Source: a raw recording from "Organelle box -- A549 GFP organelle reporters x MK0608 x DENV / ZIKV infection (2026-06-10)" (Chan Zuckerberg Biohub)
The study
Live human A549 lung adenocarcinoma cells carry a GFP organelle marker and an mCherry virus reporter. They are filmed with or without dengue or Zika virus, and with MK-0608, which blocks viral genome replication, or its solvent DMSO.

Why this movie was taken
It is one of 9 fields of the uninfected, drug-treated control (well 06, MK-0608 30 µM); companion fields are uninfected with DMSO, or dengue-infected with DMSO or drug. Nobody chose it for what it shows. Top left: GFP-G3BP1, a stress granule marker, maximum projection that may not span the whole cell depth. Top right: label-free phase, one plane. Bottom left: mCherry pAL40, a dengue infection sensor; from general knowledge, such sensors are anchored in the endoplasmic reticulum and move into the nucleus once cut by viral protease. Bottom right: merge, GFP green, mCherry magenta. Spinning-disk confocal; 4 frames at 0, 6, 12 and 18 h after the first frame; 0.352 µm per pixel. Contrast is fixed, gamma 0.7, and the brightest parts can saturate. Bleaching, drift and focus are uncorrected; cells can move, divide or detach unseen between frames.

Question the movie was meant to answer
Without virus but with the drug, how are G3BP1 and the sensor distributed in the cells, and does either, or the cells themselves, change over 18 h?

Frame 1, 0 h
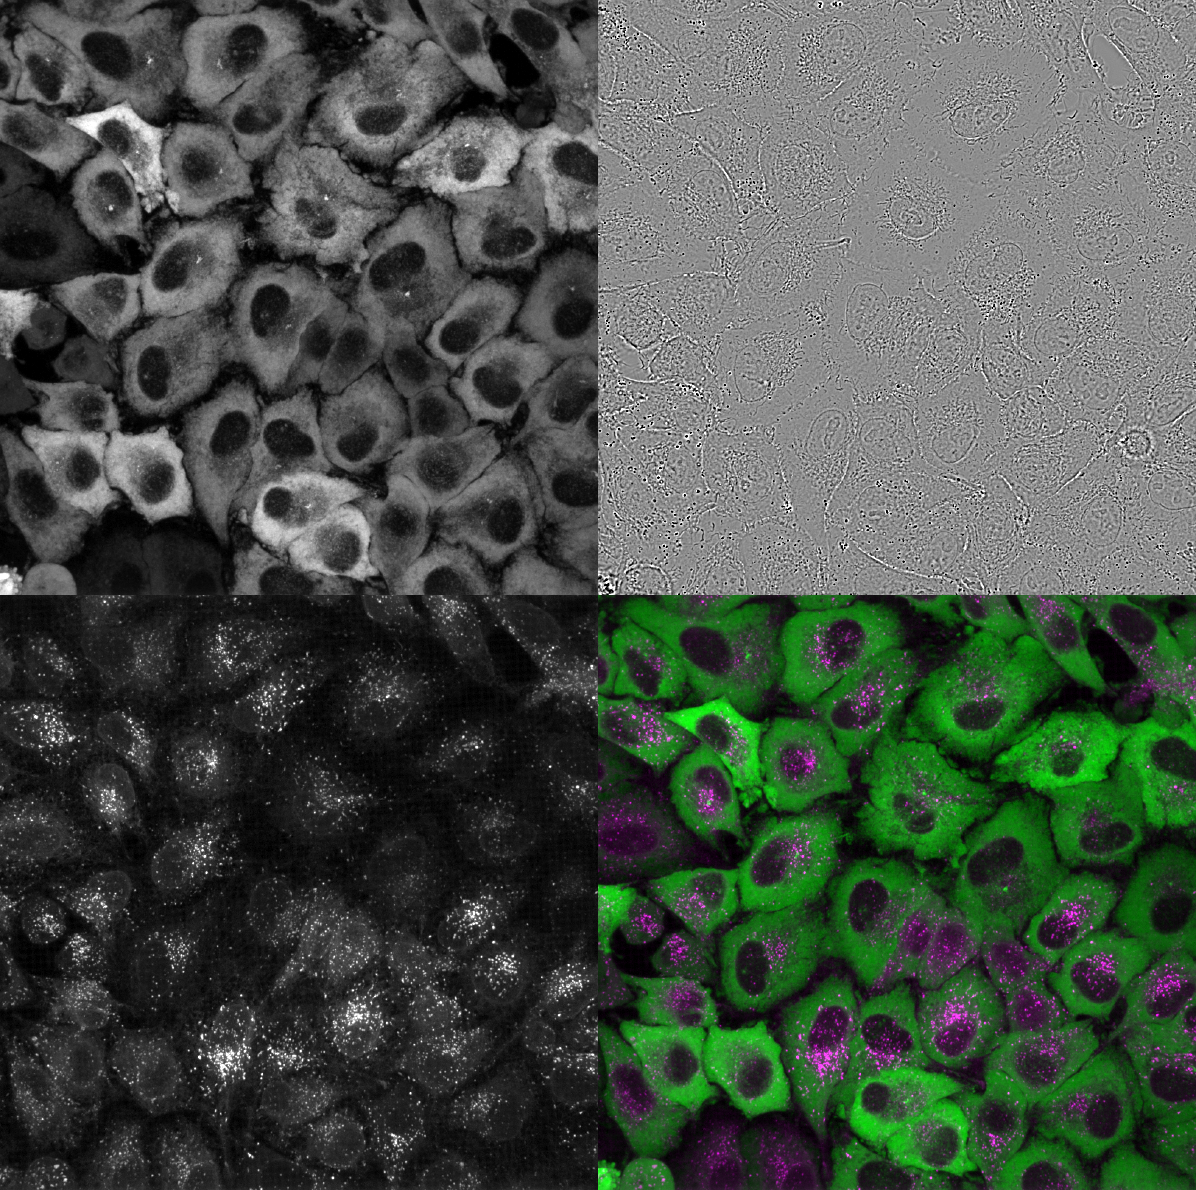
These A549 cells form a nearly confluent epithelial sheet in which two reporters read different parts of a viral response. G3BP1 is an RNA-binding protein that is normally dispersed in the cytosol; when translation initiation stalls, it condenses with untranslated mRNAs into stress granules. The sensor is expected to sit on ER membranes until dengue protease releases its mCherry to the nucleus. With no virus here, MK-0608, a nucleoside inhibitor of the viral polymerase, has no viral target, so this well tests whether the drug or culture alone disturbs either reporter.

The cells look largely unstressed: GFP-G3BP1 fills the cytoplasm and is mostly excluded from nuclei, at levels that vary widely between cells. Several cells carry one or two compact perinuclear foci, too few to resemble a full stress granule response; they could be small condensates or centrosome-associated protein. The sensor shows a weak diffuse pool plus many puncta clustered beside nuclei, probably sensor in lysosomes or aggregates, though autofluorescence is possible. Some nuclei also hold faint mCherry, so low nuclear signal cannot by itself mean infection. Most cells are flat and spread; a bright, lumpy cell at the field's corner may be dying.

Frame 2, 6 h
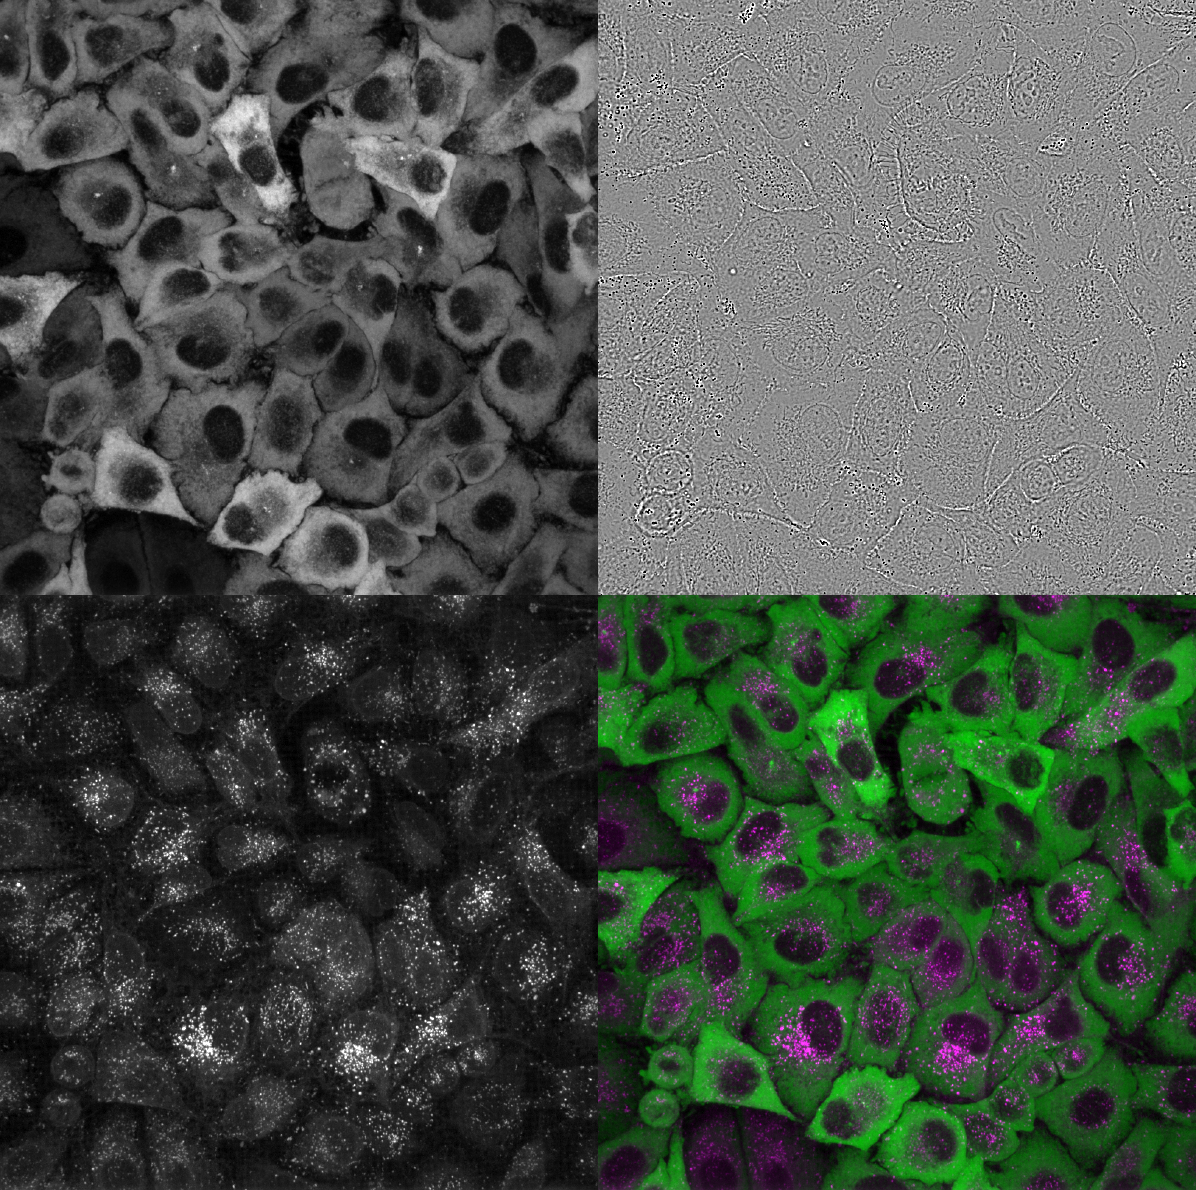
The sheet is still cycling and rearranging under the drug. Near a new gap, one cell has rounded up and lost its dark nuclear outline. GFP-G3BP1 now fills it except for a dim central band, and the sensor puncta lie around that band. This fits metaphase: with the nuclear envelope gone, G3BP1 can enter the former nuclear space, while the aligned chromosomes exclude it. Thus MK-0608 has not stopped every cell from entering mitosis, though one cell says nothing about rate. Neighbours have shifted and look more closely packed. Small rounded cells near the lower edge could be recent daughters or detaching cells.

Neither reporter shows a virus-like response. G3BP1 stays diffuse without widespread granules, and sensor puncta remain perinuclear with no general rise in nuclear mCherry. In one cell a G3BP1 focus sits amid clustered puncta, where lysosomes often gather around the centrosome, so a centrosomal origin now seems somewhat likelier than a stress condensate.

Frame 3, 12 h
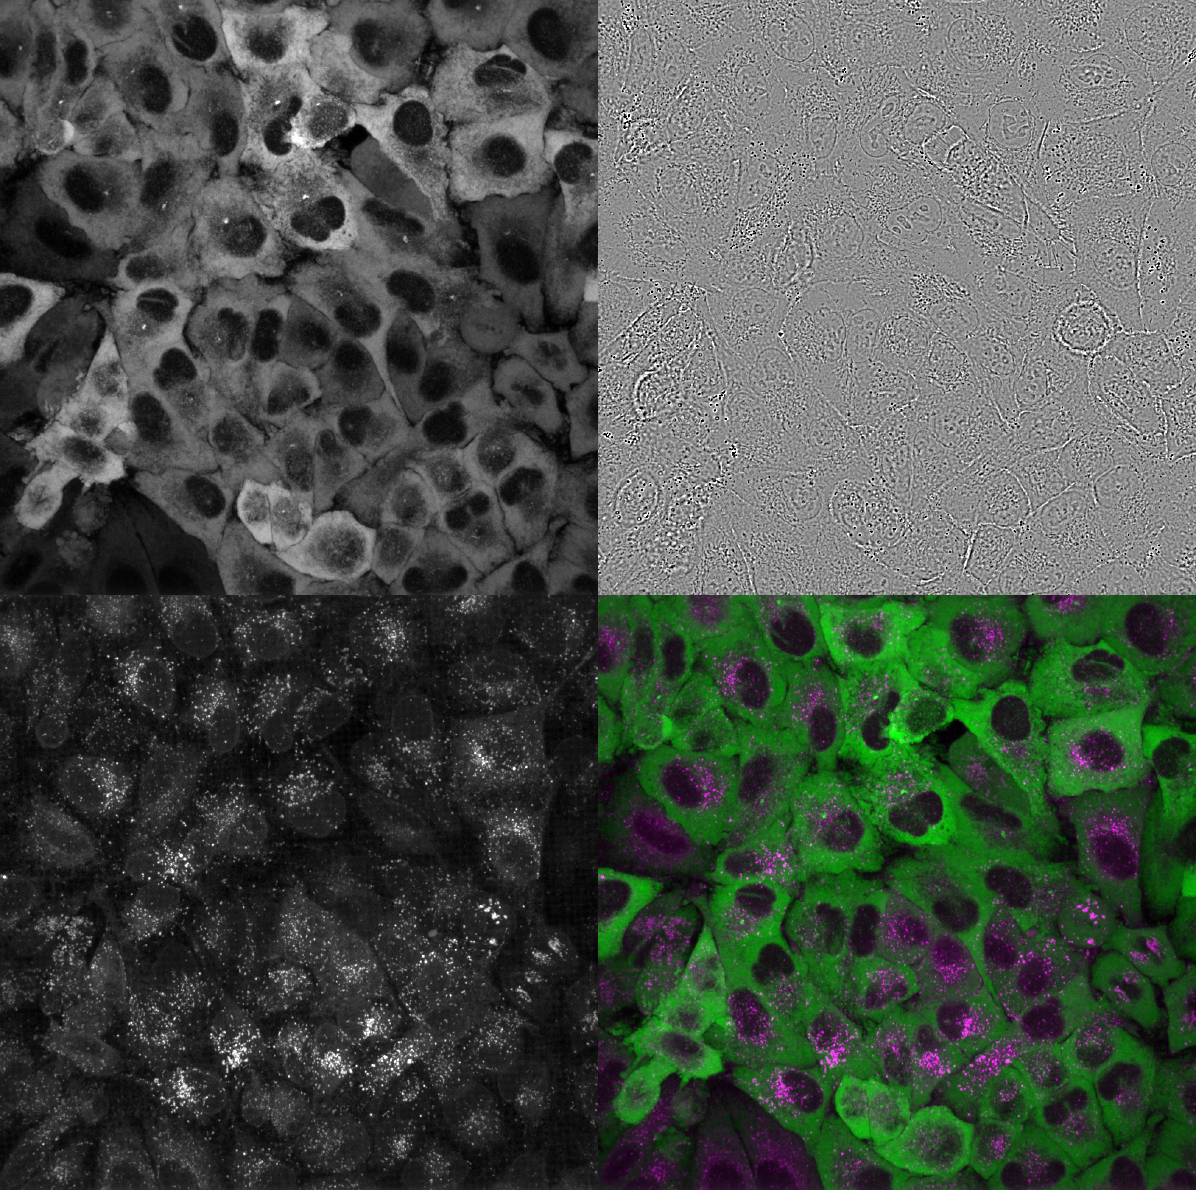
Cells are now caught at several stages of division, the strongest sign that MK-0608 has not blocked mitosis. Two adjacent cells hold small, irregular nuclei, each flanked by two compact sensor clusters, so that one cell nearly mirrors the other. This fits late telophase: nuclei are re-forming and expelling G3BP1 while each daughter keeps its share of organelles. Beside them a rounded cell, about 18 µm across, has G3BP1 throughout except for a broken dark bar about 11 µm long, which fits a chromosome plate; its coarse sensor clumps are unusual but do not argue against mitosis. A rounded high-GFP cell with a dim, irregular centre may be another. Near the lower edge, two compact high-GFP cells replace one, probably as its daughters. The metaphase cell of 6 h is no longer rounded, its gap has partly closed, and its products cannot be identified.

Some cells are probably also being lost. Near where two loose rounded cells lay at 6 h there are now dim, granular bodies, one blebbed as in apoptosis, though identity is not certain.

Several nuclei are cleft or lobed, and one is crescent-shaped beside a rounded high-GFP cell; crowding or aneuploidy could explain this. G3BP1 stays diffuse with isolated foci, and the sensor shows no general nuclear shift.

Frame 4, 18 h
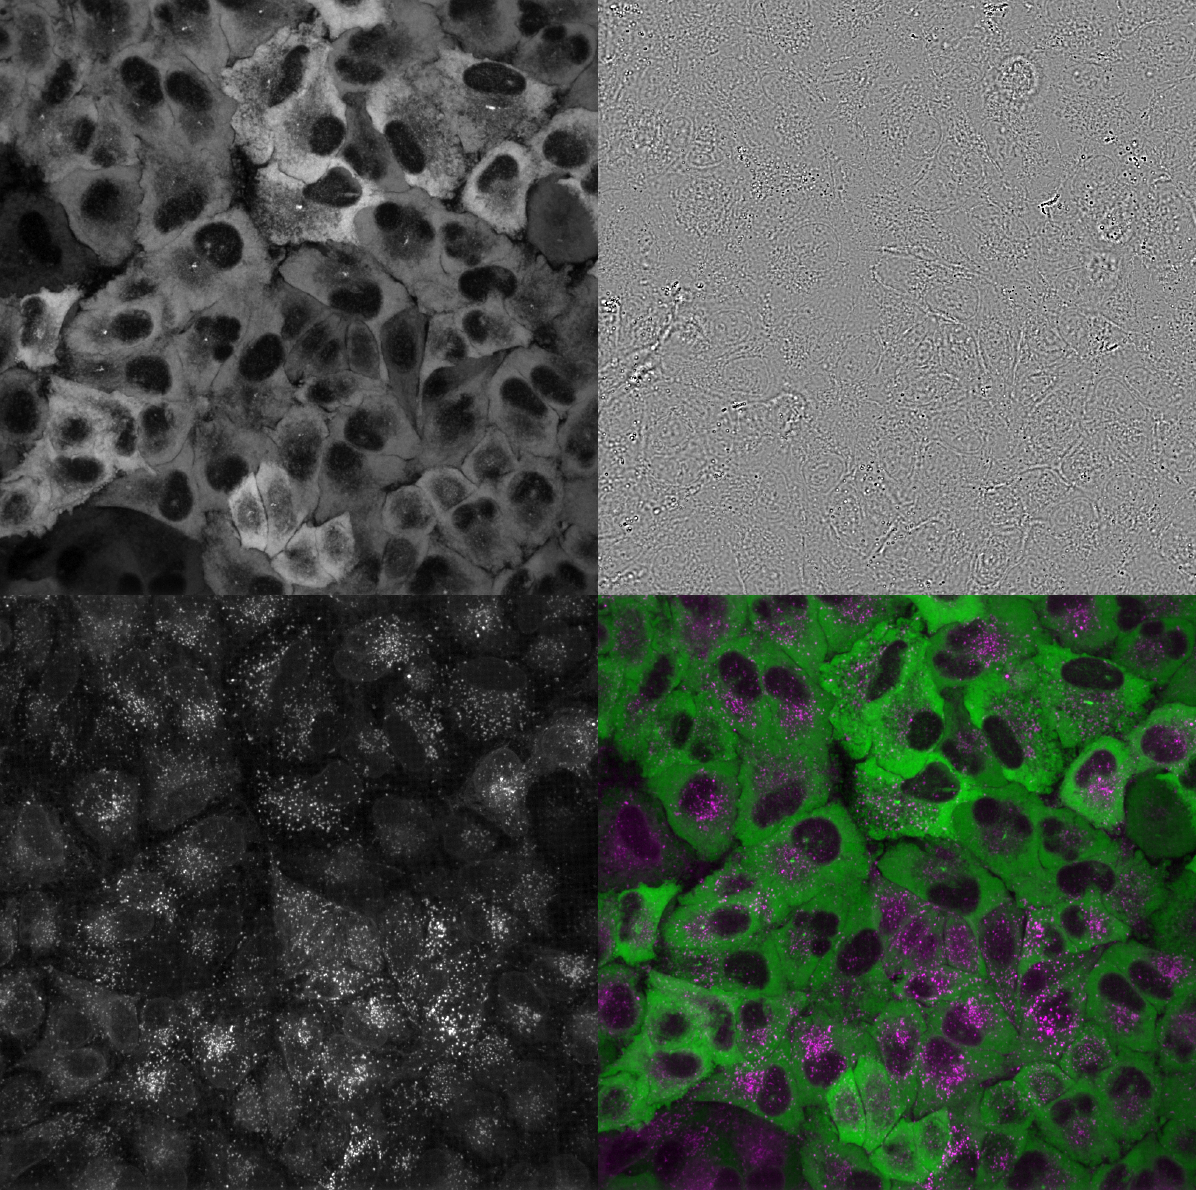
Daughters are probably settling back into the sheet, and cells are closing its spaces by spreading. At the site of the 12 h telophase pair, two adjoining cells now have full-sized, smooth nuclei that exclude G3BP1, as expected after re-entry into interphase. Near where the rounded cell with the dark bar lay, two compact cells adjoin, possibly its daughters. The earlier high-GFP daughters remain paired, and the large high-GFP cell below them has become two compact cells, probably by division. A smooth, low-GFP, sensor-poor cell now has a bulging outline 25 to 30 µm across and no clear nuclear edge; it could be entering mitosis or overlie its neighbours.

The gap among the high-GFP cells is largely covered, and those cells lie flat with broad, ragged margins that are probably lamellipodia. Sensor puncta look scattered in some of them, but barely farther from nuclei overall. The crescent nucleus and the rounded cell beside it are no longer seen; flattening may have relieved the compression, but neither can be traced.

G3BP1 remains diffuse. A few foci are rod-like, unlike typically round stress granules, so a cell structure or aggregate is likelier. Nuclear mCherry has not risen: in the typical cell it matches the perinuclear level. Over 18 h neither reporter shows a widespread response under MK-0608.

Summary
G3BP1 is an RNA-binding protein that condenses into stress granules when translation initiation stalls. The sensor should release mCherry to the nucleus only when dengue protease cuts it; a similar ER-anchored reporter does so (PMC9640912). With no virus, MK-0608 has no viral polymerase to block, so these A549 cells report the effects of drug and culture alone.

At 0 h the sheet was nearly confluent, with GFP-G3BP1 diffuse in the cytoplasm and sensor puncta beside nuclei. At 6 h one rounded cell had G3BP1 throughout except for a dim central band, consistent with metaphase. At 12 h a probable telophase pair, a rounded cell with a plate-like dark bar and a probable daughter pair lay in one field, while blebbed bodies suggested some death. By 18 h two cells with smooth interphase nuclei lay where the telophase pair had been, a second high-GFP pair had appeared, and high-GFP cells had spread across most of the gap.

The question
G3BP1 stays mainly cytosolic, with a few compact foci in some cells at all four times. The sensor stays as a weak diffuse pool plus mostly perinuclear puncta; the median nuclear-to-perinuclear ratio is 0.95 to 1.04 throughout. In one dengue-infected DMSO field the same ratio rises from 1.0 to about 8, and a few cells gain many bright G3BP1 puncta, so lasting, widespread responses of either kind would have been seen. The cells do change: they crowd, rearrange, almost certainly divide, and a few probably die.

The movie answers the descriptive question partly. The absence of a lasting, field-wide response is clear, but granules that form and dissolve within six hours could be missed. Two uninfected DMSO fields also show diffuse G3BP1, isolated foci and lobed nuclei, and one shows cells that look mitotic, so no drug effect stands out. Four frames cannot give a division or death rate.

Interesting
1. Some G3BP1 foci are compact and perinuclear, and a few look rod-like. Similar foci, some elongated, occur with DMSO, so the drug is not needed for them. They could be centrosome- or cilium-associated protein, or reporter aggregates; I am confident they exist but unsure what they are. Staining for pericentrin, acetylated tubulin and a second granule protein, with arsenite as positive control and cycloheximide to dissolve true stress granules, would separate these.

2. Cleft, lobed or paired nuclei are conspicuous at 12 and 18 h. One large cell seems to have a single nucleus at 6 h but a two-part nucleus at both 12 and 18 h, too lasting for a passing stage of mitosis. Crowding, A549 aneuploidy or failed cytokinesis could produce this. Such nuclei are also plain in DMSO, which weakens a nucleoside cause. Blind scoring with a DNA dye, membrane marker and imaging every few minutes would test this.

3. Cells with similar GFP-G3BP1 levels often adjoin, including very dim neighbours near the lower edge from 0 to 18 h. Daughters may inherit reporter expression or silencing; I am moderately confident of the pattern, less of the cause. Lineage tracking and sorting dim and bright cells for regrowth would test it, and arsenite would show whether expression level alters granule formation.

